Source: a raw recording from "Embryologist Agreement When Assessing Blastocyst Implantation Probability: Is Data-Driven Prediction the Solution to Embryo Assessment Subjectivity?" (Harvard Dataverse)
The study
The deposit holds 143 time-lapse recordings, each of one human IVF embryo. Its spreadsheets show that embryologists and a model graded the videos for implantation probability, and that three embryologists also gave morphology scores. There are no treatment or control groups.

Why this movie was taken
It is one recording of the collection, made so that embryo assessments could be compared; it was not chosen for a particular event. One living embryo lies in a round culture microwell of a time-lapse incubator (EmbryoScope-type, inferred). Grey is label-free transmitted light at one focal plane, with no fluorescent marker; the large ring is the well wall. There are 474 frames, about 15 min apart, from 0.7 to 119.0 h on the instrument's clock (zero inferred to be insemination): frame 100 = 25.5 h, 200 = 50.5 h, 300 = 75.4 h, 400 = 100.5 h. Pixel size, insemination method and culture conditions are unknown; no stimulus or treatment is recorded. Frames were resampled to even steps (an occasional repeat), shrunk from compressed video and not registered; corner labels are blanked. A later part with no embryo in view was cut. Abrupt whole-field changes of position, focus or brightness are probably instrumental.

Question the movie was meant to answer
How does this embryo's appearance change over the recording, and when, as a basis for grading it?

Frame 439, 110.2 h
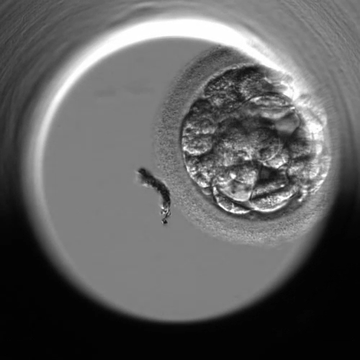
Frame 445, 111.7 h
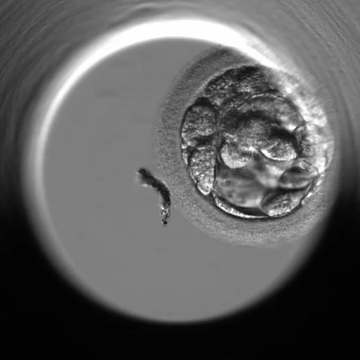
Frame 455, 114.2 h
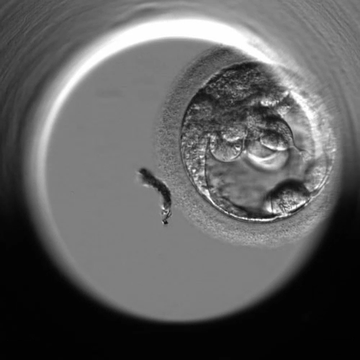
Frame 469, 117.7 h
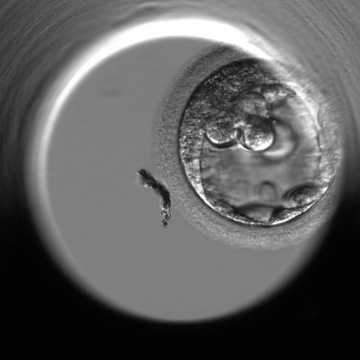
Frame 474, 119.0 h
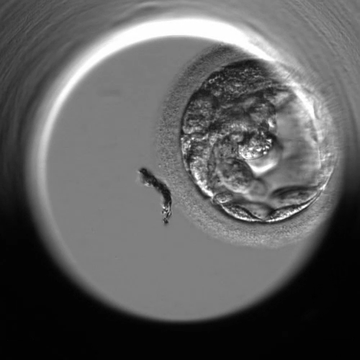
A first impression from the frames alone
Excluded cells flatten as the cavity grows and round up within about 15 min of the contraction, so they look squeezed rather than incorporated. Seen: the left cells, round and separate at 110-112 h, become a thin granular band against the zona at 114.2-117.7 h. At 119.0 h, when the embryo narrows, they show rounded outlines again. Inference: the embryo has run its own unloading test. Cells that had joined the trophectoderm should stay flat or fold with it, whereas rapid re-rounding fits separate cells compressed by cavity pressure. The apparent late rescue of excluded cells may then be only mechanical flattening. Stored elastic energy in these cells could also help push in the cavity's left side, which closes while the well-wall side stays open.

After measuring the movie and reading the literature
Flattened edge cells round up when embryo shrinks
In the last frame, as one human embryo shrank, one clear rounded cell outline reappeared among cells that had been flattened against its shell, but a wall cell of the same embryo and the wall of another embryo also rounded, so this does not show that the flattened cells had stayed outside the embryo wall.

The claim needs three tests. Junction or lineage staining and focal stacks cannot be had here. The third, whether ordinary wall cells stay flat on deflation, came out against it. So the interpretation is not supported, although the cells may still be separate.

As a human blastocyst fills, cells between cavity and zona are pressed flat. Here the left cells are rounded and separated by dark gaps at 109-112 h and become a granular wedge by 114-115 h. Between 118.7 and 119.0 h the embryo narrows (left radius 90.5 to 87.5 px). Both measured gaps deepen, by 23.9 and 12.1 grey levels, each the largest of 19 steps. One rounded outline reappears where a rounded cell sat about six hours earlier. The well does not move (0.1 px), debris and well stay equally sharp, and no frame repeats, so movement of the dish, resampling or a gross focus change is unlikely. A change of depth of the embryo itself cannot be excluded in one plane.

The count is small: one outline, one frame, one contraction. Several measurements go against a clean reversal. The lower band does not clearly round up. A gap had begun to return an hour or more earlier. The final profile resembles the rounded stage poorly (r = 0.30) and the flat stage at 117.7 h better (0.67). One of two fixed-threshold contours gave falling roughness, though it tracked badly. A granular mass rises inside the cavity at 118.5-118.7 h, before the contour shrinks, so some new outlines belong to other cells. That order also speaks against elastic recoil pushing the cavity in.

Wall cells do not stay flat. In this embryo the lower wall cell facing the cavity becomes a rounded lens in the same frame (by eye). In VMIP_960 a contraction made a smooth wall scalloped (roughness 0.44 to 1.12, radius 81.2 to 77.9 px), smooth again two hours later (0.33). That embryo later expanded and herniated. Its contraction came at early cavitation, so its junctions are inferred, not seen. Rounding therefore does not separate joined from excluded cells. Pressure as the cause is inferred.

Of the other movies, 0 of 3 show excluded cells re-rounding, and two could not test it. Compression of excluded cells is already suggested in human time-lapse, and a bovine study presumed that expansion hides perivitelline fragments and recovered them by mechanical hatching. What remains new is one example of an outline reappearing on natural deflation. The source paper could not be opened; the record does not mention it.

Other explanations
1. First reader: separate, never incorporated cells, merely squeezed (about 45%, compatible with the best explanation). For: they look separate and outside the cavity wall at f445. Against: its test assumes joined cells stay flat or fold, which failed in 2 of 2 comparators.
2. Cells joined the wall or polar region and rounded as wall cells do (about 40%, also compatible). For: the comparators; the wedge is the only visible lining on the left. Against: no junction evidence.
3. Depth change or other cells entering view explains the 195-227 deg outline: about 20%. For: inner mass at f472-473, lower zona-patch sharpness at f474. Against: debris and well sharpness unchanged, same place as the earlier cell. No focal stack.
4. Stage movement, repeated frame, resampling or compression: under 5%.
5. Elastic energy in these cells pushes the left side in: about 5%; untested, and the inner mass appears before the contour shrinks, the wrong order.

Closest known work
Nearest opened: PMC13059644 (passages), human time-lapse; suggests excluded blastomeres may be compressed against the zona, giving a smoother trophectoderm look. Same: the flattening idea. Differs: a discussion remark, no shape followed through a contraction. Left as new: only a single example of one outline reappearing on natural deflation.
PMC7813684 (passages): bovine; presumed fragments hidden by blastocyst pressure against the zona; found in more than 42% of expanded blastocysts after mechanical hatching. Differs: species, fragments, mechanical hatching.
PMC9883889 (passages): defines excluded and extruded cells; 153 of 281 morulae partially compacted. No late shape change in the passages.
PMC10772106 (passages): exclusion or extrusion as possible self-correction; no mechanics in the passages.
PMC6993166 (passages): defines contraction as trophectoderm separating from the zona, 8.59-89.95% in size; no cell rounding in the passages.
PMC6993169, PMC10546075, PMC11247853: search abstracts only, collapse against outcome or ploidy.

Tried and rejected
Stage movement (0.1 px), repeated frame and gross focus jump: not supported. Return of the whole cell pattern to its pre-flattening state: rejected, r = 0.30. Automatic band thickness and first DP contour discarded. Other movies searched for contractions by frame difference and viewed. Searches found no direct report of excluded cells rounding on collapse. Not possible here: focal stacks, junction or lineage staining, frames after 119.0 h.

